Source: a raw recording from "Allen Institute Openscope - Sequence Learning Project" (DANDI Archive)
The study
Head-fixed mice on a running wheel passively watch three 2 s greyscale natural movie clips (A, B, C) while a multi-plane two-photon microscope images four visual cortical areas at two depths each. Random-order sessions come before and after training sessions with the fixed sequence A-B-C. The project asks whether cortical neurons come to predict a learned sequence, and whether this is common to several areas.

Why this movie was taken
It is one of many routine recordings, not chosen for what it shows, and may be uneventful. It covers repeats 263-273 of 500, 26 min into a training session with no earlier one on record. Awake female mouse 688425 (145 days; Cux2-CreERT2;Camk2a-tTA;Ai93) has GCaMP6f in upper-layer excitatory neurons, brighter when a cell fires. One plane, anteromedial visual cortex (AM), 175 µm deep. Left: fluorescence, fixed contrast. Right: dF/F against each pixel's median in this clip, 0% black to +120% white, extra smoothing, dim pixels damped; flickering speckle is noise. 142 frames over 59.32 s (about 0.42 s apart), each averaging 4 raw frames; 1.21 µm per pixel. Clips change every 2 s (B at 0.8 s, C 2.8, A 4.8, and so on). Running speed is 0 until about 24 s, then varies from 0 to 9 cm/s. Motion-corrected by the authors; no bleaching correction; the view may be rotated or mirrored.

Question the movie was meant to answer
Which cells in this field change in brightness, when, and does this relate to the clips or to running?

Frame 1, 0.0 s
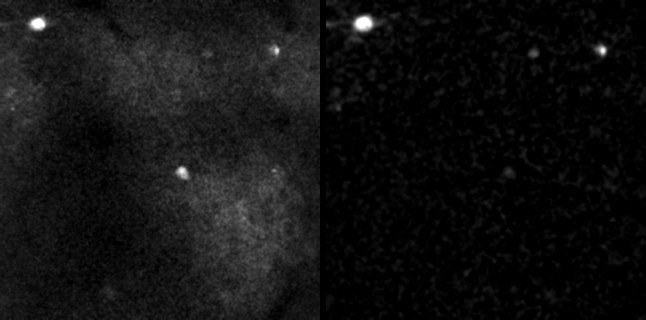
Layer 2/3 excitatory neurons in AM, a higher visual area, combine visual input with signals from other cortical areas and with behavioural state. When one fires, voltage-gated calcium channels open and GCaMP6f brightens within tens to hundreds of milliseconds, then fades over roughly a second or less as calcium is cleared. A short burst should therefore last only a few of these averaged frames, and prolonged brightness implies repeated firing. The clips switch every 2 s in fixed order, so a clip-driven cell should recur every 6 s; a running-related cell should change after about 24 s.

Now, with clip A on and the mouse still, activity is sparse, as is typical of upper layers. One soma near the field's edge is far above its own median, saturating the dF/F scale, so it is probably in or just after a burst. A smaller spot on the opposite side is also strongly raised, and a third beside it only weakly. The bright soma near the centre is barely above its median: its brightness is mostly baseline, perhaps from high indicator expression or steady firing. The diffuse glow is probably neuropil, mixed dendrites and axons, with darker zones perhaps shadowed by vessels. One frame cannot link any cell to clip A.

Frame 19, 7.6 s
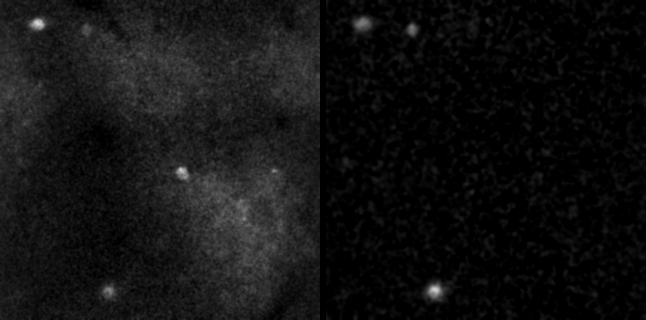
Different neurons fire in turn while the mouse is still, so running cannot explain these changes. The edge soma stays saturated to about 1.3 s, declines to about 5 s, rises again to a peak at 5.9 s and has dropped by 7.6 s. The first decline outlasts GCaMP6f clearance, so its firing probably tapered off rather than stopping.

Two other somata start to rise at 4.2-4.6 s, in the last half second of C, peak at about 5.0 s and are gone by 6.3 s, as expected of short bursts. Because they start before A's onset at 4.8 s, that onset cannot have triggered them; late-C drive or anticipation of A could. The opposite-side soma saturates again at 5.9 s, 1.1 s into A, the same phase at which it was first bright, and has nearly cleared by 6.7 s. It and the edge soma are candidates for A-linked responses, but two passes could coincide by chance. The lower soma rises in C, dips, then peaks late in A and persists into B; being near baseline at 0.0 s argues against a reliable A response. The central soma only fades from slightly raised to its median by about 2.5 s, supporting a high baseline.

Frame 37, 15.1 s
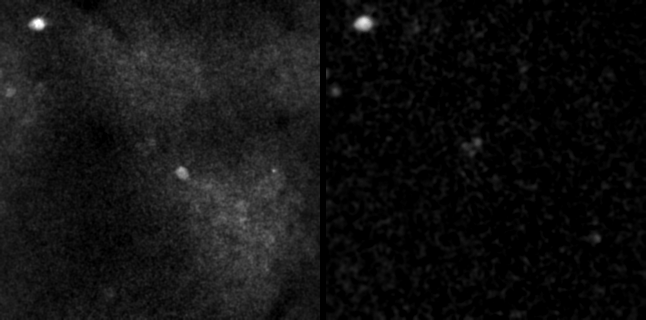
The edge soma fires another strong burst late in clip A, with the mouse still at rest. It had returned to near its median by 10.1-11.4 s, rises at 12.2 s and saturates at 12.6 s with several dendrites lit around it. Back-propagating spikes probably open calcium channels along those branches, though local dendritic spikes could contribute. By 13.9 s the dendrites are dark while the soma remains saturated, and at 15.1 s it is still raised: thin processes clear calcium faster than the soma, and some firing may continue.

Rises around 0, 5.9 and now 12.2 s, all 1.1-1.4 s into A, strengthen the case for an A-linked response, though three passes are few. Firing so close to B could also be anticipatory; that cannot be separated here. The opposite-side soma is only weakly raised at 11.8-12.6 s, so if A drives it, the drive varies in strength.

The lower soma fades after 7.6 s and does not return in the next A or B, so it is not reliably locked. Two upper somata bright at 8.8 s, as C starts, are not raised at 15.1 s, and a lower-field soma fires at 10.1-10.9 s, in mid to late C, again showing variable, sparse firing.

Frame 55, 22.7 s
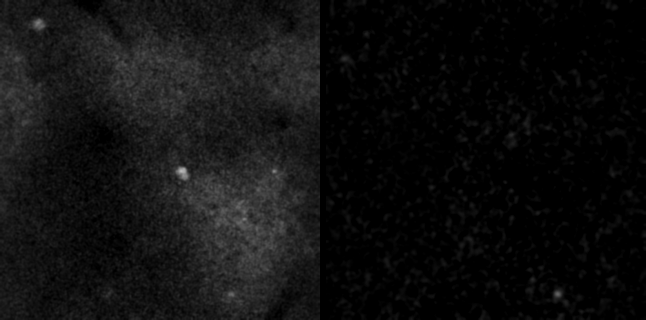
The edge soma's firing tapers off, and the next clip A does not restart it. It falls from strongly raised at 15.1 s to weakly raised at 16.4-17.7 s, barely raised at 18.9 s and near its median from 20.2 s. A strong burst late in A should still have shown at 18.9 s, so this weakens the earlier A-linked reading: the response is unreliable, or the three matches came from slow, internally generated bursting. Its slow decline again suggests dwindling spikes, not calcium clearance alone. The opposite-side soma is weakly raised at 17.7 s, 0.8 s into the same A.

Other neurons fire briefly in turn. A lower-field soma is weakly raised early in C, brighter at 16.0-16.4 s and nearly clear by 17.7 s; it also fired in the previous C, at 10.1-10.9 s, so it is a C candidate. A small soma near the central one is weakly raised at 15.1 s and brighter at 21.5 s, both early in C, making it a second tentative C candidate. Another lower-field soma is raised at 22.7 s, just before A.

At 20.2 s no soma stands out, and the mouse is still stationary, so this turnover needs no running.

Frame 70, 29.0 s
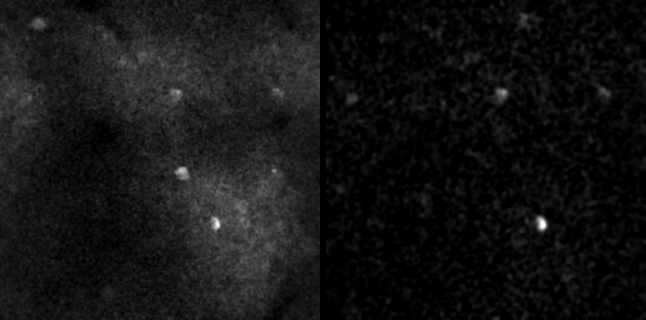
More upper-layer neurons are active together by the end of this interval, after the mouse has started running. Before that, the opposite-side soma fires again at 23.6-24.0 s, 0.7-1.1 s into A, close to its earlier phase, which strengthens its A link. No soma stands out at 24.8 s, about when running begins. From 26.1 s different cells brighten in turn, at 28.2 s several somata are raised together 1.3 s into C, and one lower soma saturates at 28.6-29.0 s. Running-related arousal often raises gain in V1, but in AM activity during visual stimulation has been reported to correlate negatively with speed on average, with cells of both signs (PMC8967903). Arousal may contribute here, but clip C or coincidence could too, and running may have moved tissue slightly through the focal plane.

The edge soma misses late A again, further weakening its A-linked reading. The saturated soma, already at its peak 0.3 s before A, is one of the two that fired around the earlier switch from C to A at 4.6-5.0 s, so it is a late-C candidate. A soma beside the central one peaks at 26.5 s, late in B; it is not the earlier C candidate, which lies elsewhere. A left-edge source is also bright late in B, at 26.1 s.

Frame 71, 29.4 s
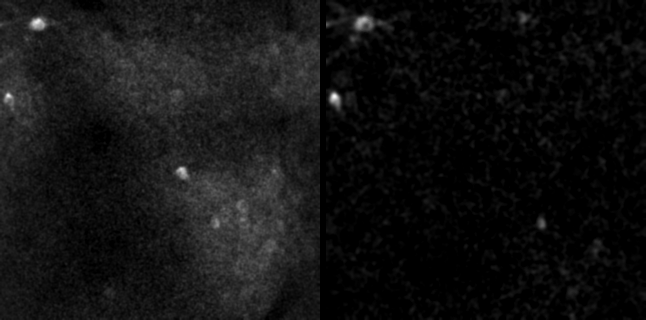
Activity passes to different neurons within 0.4 s, early in clip A while the mouse is in its running period. A soma at the field's edge, apparently the one followed earlier, brightens with short dendrites lit on either side. This again fits a burst with spikes back-propagating into its branches, and a focus shift would not easily light soma and branches together. A second soma, at the field margin below it, goes from unremarkable to saturated, while a neighbour weakly raised at 29.0 s almost fades.

The lower soma falls from saturation to weakly raised, and the upper somata lose most of their signal. GCaMP6f clearance after a short burst could be that fast, but their joint fall, with a dimmer background, also fits a brief axial tissue shift at 29.0 s, so that frame is weaker evidence for running-raised activity than I suggested.

Firing 0.6 s into A could be onset-driven, but the edge soma's earlier high points came late in A.

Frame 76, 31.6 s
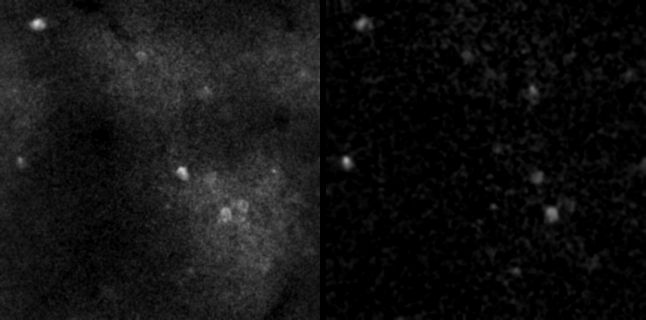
The edge soma fires another strong burst late in clip A: it is already raised at 29.4 s, saturates at 30.3 s with dendrites lit on both sides, then fades during B to weakly raised by 31.6 s. This decline, much shorter than its earlier ones, suggests a compact burst followed by calcium clearance. It partly revives the A-linked reading, now as an unreliable response with missed passes; running or intrinsic bursting could also contribute. Its smooth course makes a focus shift an unlikely explanation.

Other neurons flash briefly. The margin soma almost vanishes by 29.9 s, while an upper soma brightens for that frame alone. Short bursts could do this, but so could running-related movement through the focal plane.

By 31.6 s, 0.8 s into B, several scattered somata are raised together. One beside the central soma was already weakly active at 30.7 s, before B, so clip onset cannot explain it; the others could be B-driven, running-modulated or newly in focus.

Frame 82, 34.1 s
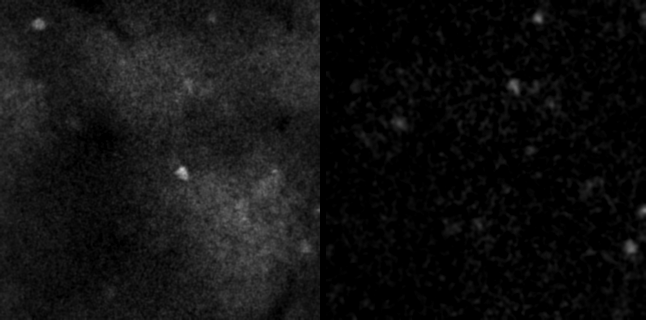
The neurons raised in clip B fall quiet, and a different group rises about 1 s into clip C. The soma beside the central one was weakly raised at 31.6 s, saturates at 32.0 s, then fades to near baseline by 33.2 s, as expected of a compact burst followed by GCaMP6f clearance. Its smooth course makes a focus shift unlikely. It also fired late in the previous B, at 26.5 s, so loosely B-related firing is possible.

Two left-edge sources fire one after the other: the lower fades from 31.6 s as the upper rises at 32.0 s, peaks at 32.4 s, 1.5 s into B, and vanishes by 33.2 s. The upper was bright late in the previous B too, at 26.1 s, which makes it a B candidate. An upper soma peaks right at the switch to C but was already faintly raised at 32.4 s, so C's onset alone cannot explain it. The A-burst edge soma returns to near its median by 32.8 s.

By 34.1 s several scattered somata are moderately raised. Three lie where somata rose at 28.2 s, at nearly the same moment of the previous C, so clip C may recruit them; a repeated focus shift is the main alternative.

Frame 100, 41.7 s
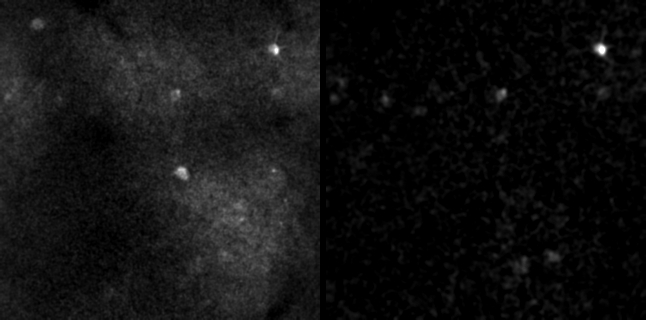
Small, changing groups of neurons keep firing in turn, and several now recur at fixed moments of the clips. The opposite-side soma saturates at 35.8 s and again at 41.7 s, 0.9 and 0.8 s into successive A clips, and clears within about a second of its first peak. Together with 0.0, 5.9 and 23.6 s, this makes a response driven by clip A, with variable strength, the best reading. The edge soma stays at or below its median through both A clips.

Several somata raised in C at 28.2 and 34.1 s rise again at 40.0-40.4 s, 1.1-1.5 s into C. A shared response to C, or an approach to A, now looks more likely, though a repeated running-related focus shift could also expose the same cells. The lower left-edge source is bright in B at 37.9 s, about 6 s after it fired before, making it a B candidate. The soma just above the central one fires at 35.3 s and again at 41.2 s, both within 0.4 s of A's onset, together with two distant somata, a tentative onset response.

At 38.7-39.1 s the field is nearly silent despite running, so running does not hold activity up continuously, although more somata are active on average than at rest.

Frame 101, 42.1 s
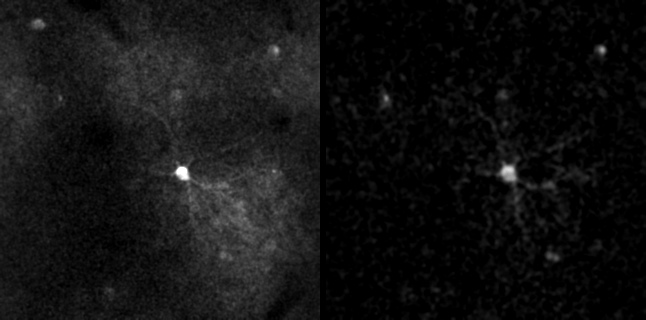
The central soma, bright but nearly flat in the frames described so far, now fires a strong burst late in clip A. Within 0.4 s it rises from its median to near the top of the dF/F scale, and several dendrites light up around it, reaching many soma widths away. Spikes probably back-propagated through much of its arbor, opening calcium channels along the branches, though local dendritic spikes could add to this. A focus shift is unlikely, because soma and branches brighten together while other somata dim. The large rise also shows that this cell's high baseline had not saturated its GCaMP6f, which favours high expression over sustained strong firing.

The opposite-side soma drops from saturation to moderately raised, as expected when its compact A burst ends, and the edge soma stays quiet. A small source toward the other side strengthens. The central cell was quiet through earlier A clips, so this single burst does not establish a link to A or running.

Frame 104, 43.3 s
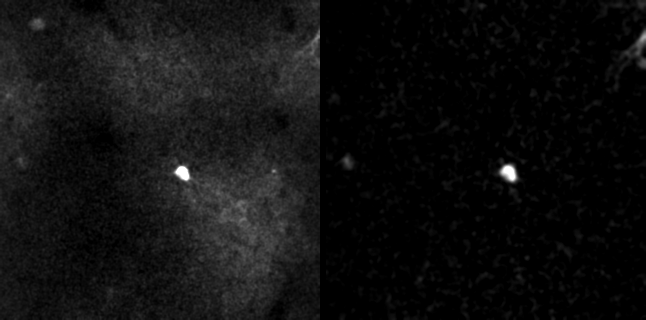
The central neuron's burst was still building at 42.1 s. At 42.5 s, late in clip A, its soma saturates and nearly its whole in-plane arbor lights up, with branches radiating in all directions, which supports back-propagating spikes over a local spike in one dendrite. The dendrites have mostly faded by 42.9 s, just as B begins, and are dark at 43.3 s, while the soma stays saturated. Thin branches, with more membrane per volume, probably clear calcium faster, and firing has probably dropped. A slight focus shift could contribute, since the soma's outline changes and several weak sources vanish together at 42.9 s.

The opposite-side soma is near baseline by 42.5 s, so its A burst was over before the central cell's peaked. At 43.3 s, 0.5 s into B, another cell's branching dendrites brighten at the field margin; they converge there, so their soma probably lies outside the view. The lower left-edge source also appears, its third successive B clip, after 31.6 and 37.9 s.

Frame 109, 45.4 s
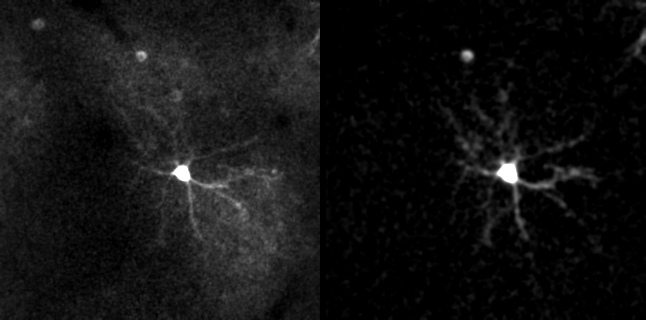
The central neuron fires a second strong burst about 3 s after its first, this time early in clip C. Its soma fades from saturation to moderately raised by 44.2-44.6 s, as expected of calcium clearance with little further firing. It then climbs at 45.0 s, within 0.2 s of C's onset, and saturates at 45.4 s as branches light up on all sides, again suggesting back-propagating spikes. One burst late in A and one in C, with no comparable response in the C clips described before, favour intrinsic or state-related burstiness over clip-locking, though C's onset could have helped trigger this one.

The margin cell's dendrites go dark by 44.2 s and brighten again with this burst, perhaps through shared input, coincidence or a small focus shift. Other somata fire in brief turns: one upper soma peaks late in B, and another, raised in C at 27.8 and 39.5 s as well, appears in C.

The two left-edge sources again fire in order, the lower until about 43.8 s and the upper peaking at 44.6 s, 1.7 s into B. They followed the same order at 31.6-32.4 s, which supports B drive at two different moments of the clip.

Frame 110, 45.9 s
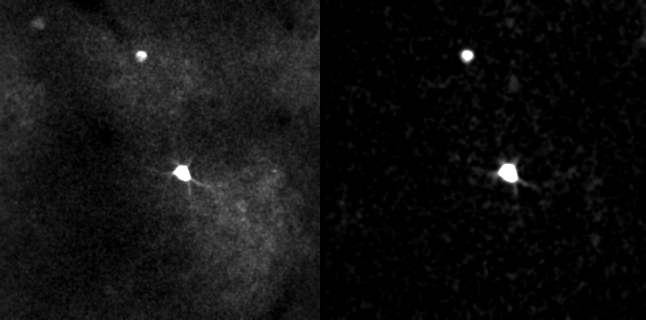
The central neuron's second burst is ending, and calcium leaves its arbor from the thin branches inward. Within 0.4 s, about 1 s into clip C, the distal dendrites go dark and only short stumps next to the soma stay lit, while the soma remains saturated. Thicker proximal branches have less membrane per volume, so they probably extrude calcium more slowly; weaker spike invasion of distal branches could add to this. The saturated scale hides whether the soma is still firing a little. The same sequence followed the first burst, so it looks like a property of the cell.

The margin cell's dendrites fade as well, so the two arbors have now brightened and dimmed together, consistent with shared input or coincidence. A focus shift looks less likely, because the central soma keeps its outline and an upper soma goes from moderately raised to saturated. That upper cell also fired in C at 27.8 and 39.5 s, so its burst in mid-C now makes it a C candidate.

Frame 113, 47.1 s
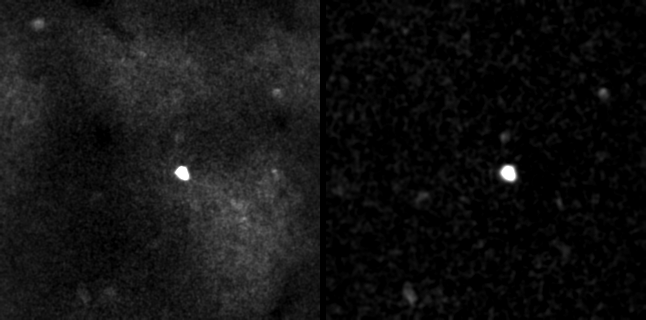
The central neuron's second burst winds down, but calcium stays high in its soma. The proximal stumps are almost dark by 46.3 s, completing the inward clearance, yet the soma is still saturated at 47.1 s, about 1.7 s after the dendrites lit up. At a similar delay after its first burst it had fallen to moderately raised, so this burst probably left a larger calcium load, added to what remained from the first, or a few spikes continue.

The upper C candidate was at its peak at 45.9 s, is weak by 46.7 s and gone by 47.1 s, a compact burst and ordinary GCaMP6f clearance. A lower-field soma flashes at 46.3 s, in mid-C, where one fired in C at 10.5 and 16.0 s.

The group raised in C at 28.2, 34.1 and 40.0 s is mostly quiet this time, so its C response is unreliable. At 47.1 s, 0.2 s into A, three widely separated somata, including the one above the central cell, rise weakly together, as the same three did at 35.3 and 41.2 s. That repetition favours a response at A's onset over a focus shift, though the slightly raised background leaves the latter possible.

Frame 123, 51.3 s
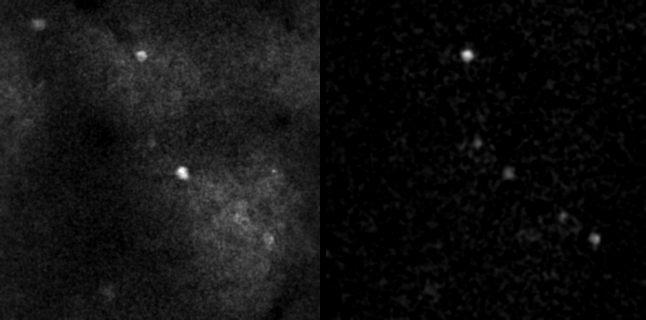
The central neuron recovers from its second burst without firing a third. Its soma comes off saturation and falls almost smoothly to weakly raised by 50.1-51.3 s, with no dendrites relighting. This takes several seconds, slower than GCaMP6f clearance alone, so a large calcium load, indicator buffering or a few tapering spikes probably prolong it. Neither the frames late in A nor 51.3 s, 0.5 s into C, repeats the bursts seen at similar phases, so any link to the clips is unreliable.

Other neurons fire compactly around it. The opposite-side soma is bright at 47.5-48.0 s, 0.6-1.1 s into A, and mostly faded 0.4 s later, keeping to its usual phase. The upper left-edge source is barely visible at 50.1 s, bright at 50.5 s, late in B, and gone by 51.3 s, as it was late in B at 26.1, 32.4 and 44.6 s. This firing continues during 48-51 s although the mouse has stopped running.

By 51.3 s the upper soma that burst in the previous C is bright again, 0.5 s into C, and a few others are weakly raised. C probably drives that cell, since this is its fourth C clip of the last five.

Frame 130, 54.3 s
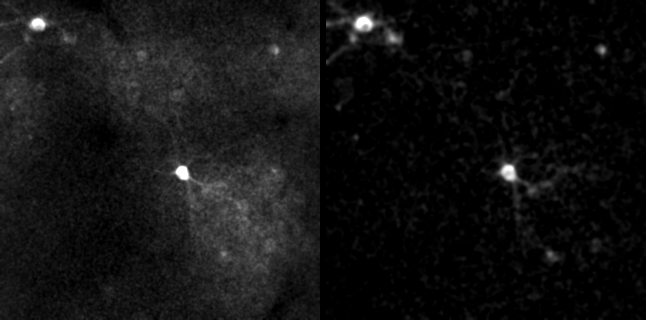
The central neuron and the edge soma burst together late in clip A, both with dendrites lit. The edge soma, the A-burst cell of the first half minute, is moderately raised at 53.9 s and saturates by 54.3 s. The central soma rises from near its median to near the top of the scale between those frames, with branches lit below and to one side. Back-propagating spikes again fit, and a focus shift would not easily light both cells' branches while other somata dim.

The central cell's first burst came at nearly the same phase, 1.2-1.4 s into A, and the edge cell's rises at 5.9, 12.2 and 29.4 s also fell within A. Input tied to A, or to the approaching B, could explain this, so clip-locking should not be dismissed. However, the edge cell was silent at the central cell's earlier bursts, the A between brought no new central burst, and the central cell also burst in C, so coincidence remains possible.

The opposite-side soma rises by 53.4 s, peaks at 53.9 s, 1.0 s into A, and is already fading. It has now brightened in every A pass, strongly in seven of ten. The upper soma peaks mid-C at 51.7 s and nearly fades by 53.4 s, while lower somata active in C go quiet.

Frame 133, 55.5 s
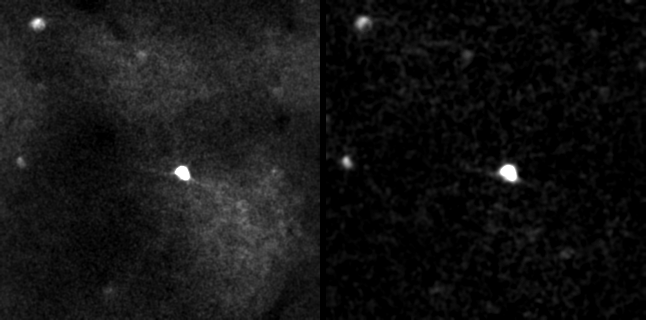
The central neuron's burst peaks just before clip B begins, while the edge neuron's burst is already winding down. The central soma saturates at 54.7 s as branches light up in nearly every direction. By 55.1 s, 0.2 s into B, only short stumps remain, yet the soma is still saturated at 55.5 s. This repeats its first burst (partial arbor, nearly whole arbor, then dark branches), at nearly the same late phase of A. Back-propagating spikes followed by faster clearance in thin branches fit both.

The edge cell's dendrites have mostly faded by 54.7 s and its soma is only moderately raised by 55.5 s, so it leads the central cell by roughly one frame. This is their only pairing, so it cannot show shared or direct input. The opposite-side soma, by contrast, peaked about one frame before the central cell's rise both times that cell burst in A, as expected if each follows its own moment of the clip.

The opposite-side soma fades by 54.7 s, completing its short burst. The lower left-edge source brightens at 55.5 s, 0.6 s into B, where it also fired in B at 31.6, 37.9 and 43.8 s, supporting B drive.

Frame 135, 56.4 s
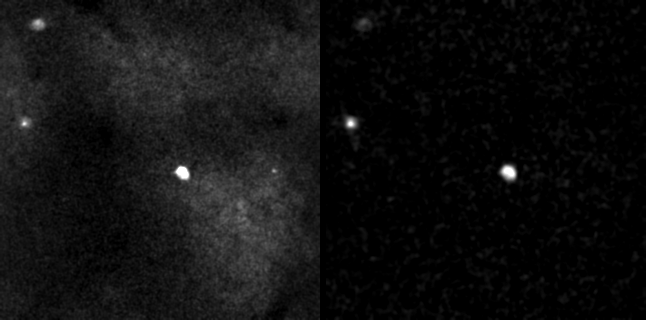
The two small sources at the left edge fire one after the other during clip B, which strengthens the case for B-linked activity. The lower one, bright at 55.5 s, is weak by 56.0 s and gone by 56.4 s. The upper one appears at 56.0 s and is brighter at 56.4 s, 1.5 s into B. The same order occurred at 31.6-32.4 and 43.8-44.6 s, and the upper source was also bright late in B at 26.1 and 50.5 s. The upper one has therefore followed five of the last six B clips at nearly the same phase, so different moments of the clip probably drive each. A focus shift could help exchange them, since the background and other weak sources dim at 56.0 s, but it would not readily explain the repeated timing.

The central neuron's last dendritic stumps are dark by 56.0 s and its soma begins to dim by 56.4 s, while the edge soma becomes weak. Both bursts are clearing.

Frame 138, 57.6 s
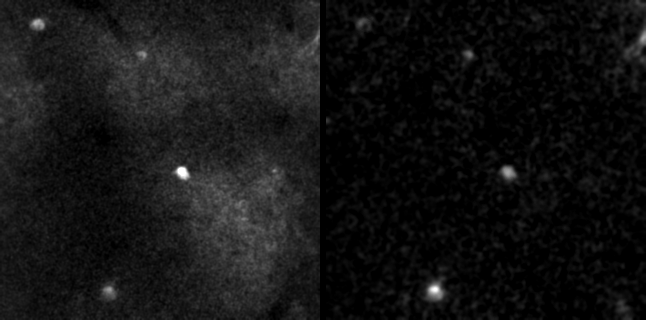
Activity passes from the B-active cells to a different group as clip C begins. The upper left-edge source is already fading at 56.8 s, the switch itself, and gone by 57.2 s, completing a compact burst that began late in B. A lower soma is barely visible at the switch, clearly raised 0.4 s later and brighter still at 57.6 s, so it is probably firing over several hundred milliseconds. It lies where the lower soma rose early in C at 3.4 s, but that cell also peaked in A at 6.3 s and then stayed quiet or nearly so, so C may drive it only occasionally.

Branching processes brighten at the opposite field margin from 57.2 s. They lie where the margin cell's dendrites lit before, and now light without a central burst, which weakens my suggestion of shared input. The upper soma that burst in the last two C clips also rises, more weakly, at 57.6 s, 0.7 s into C, adding to its C link.

The central soma declines smoothly with no dendrites lit, consistent with calcium clearance.

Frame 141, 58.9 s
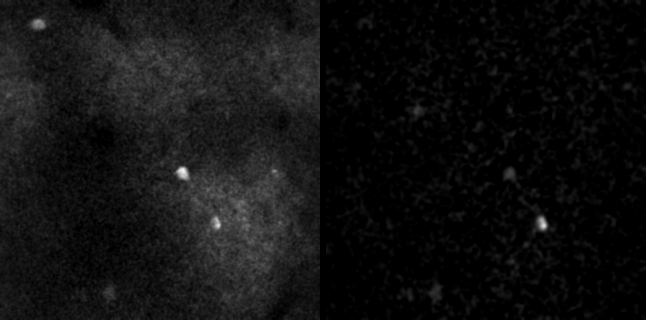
A neuron just below the central one fires as clip C gives way to A, as it has at several earlier switches. Its soma is faint at 58.5 s, 0.4 s before the switch, and bright at 58.9 s, as A begins. A soma at the same place was bright at about 5.0, 28.6, 34.5, 40.8 and 53.0 s, all within about half a second of a C-to-A switch. Because the rise usually starts in C, A's onset alone cannot explain it; drive from the end of C or anticipation of A both fit, and the fixed order cannot separate them. A faint thread from the soma toward the central cell may be a dendrite, but it is close to the noise.

The lower soma had already peaked at 57.6 s. It drops by 58.1 s and is only weakly raised by 58.9 s, as expected of a compact burst in C followed by GCaMP6f clearance. The margin processes are dark by 58.1 s. A few small upper somata are raised for that frame alone, 1.2 s into C, two of them where cells rose at 28.2, 34.1 and 40.0 s, so C drive is likelier than a focus shift. The central soma keeps fading smoothly, over 4 s after its burst peaked, again slower than indicator clearance alone.

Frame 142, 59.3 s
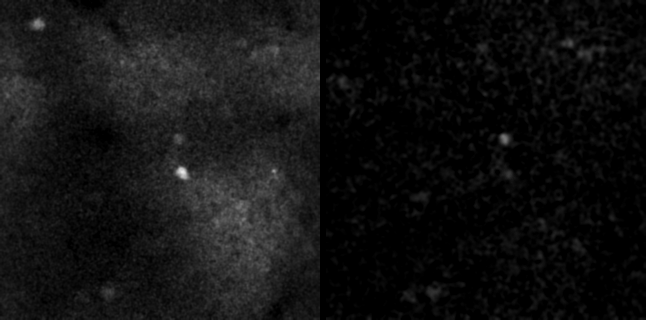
Activity moves from the soma below the central neuron to one just above it, 0.4 s into clip A. The lower of the two falls from bright to barely detectable within 0.4 s, and the faint thread disappears with it. A short burst followed by GCaMP6f clearance could end this quickly, but weak upper sources appear at the same time, so a small focus shift may exaggerate the exchange. The central soma continues to clear calcium and is close to its median.

The soma above is only moderately raised. It was also raised at 35.3, 41.2 and 47.1 s, so this is its fourth appearance within the first 0.5 s of A in the last five passes, which supports a response to A's onset. The opposite-side A cell is just becoming visible, earlier in A than its usual peak.

Overall, this field shows sparse, brief firing in which many cells recur at their own moments of the 6 s sequence, though few respond on every pass. More cells are active after running begins, although activity falls nearly silent at moments within that period.

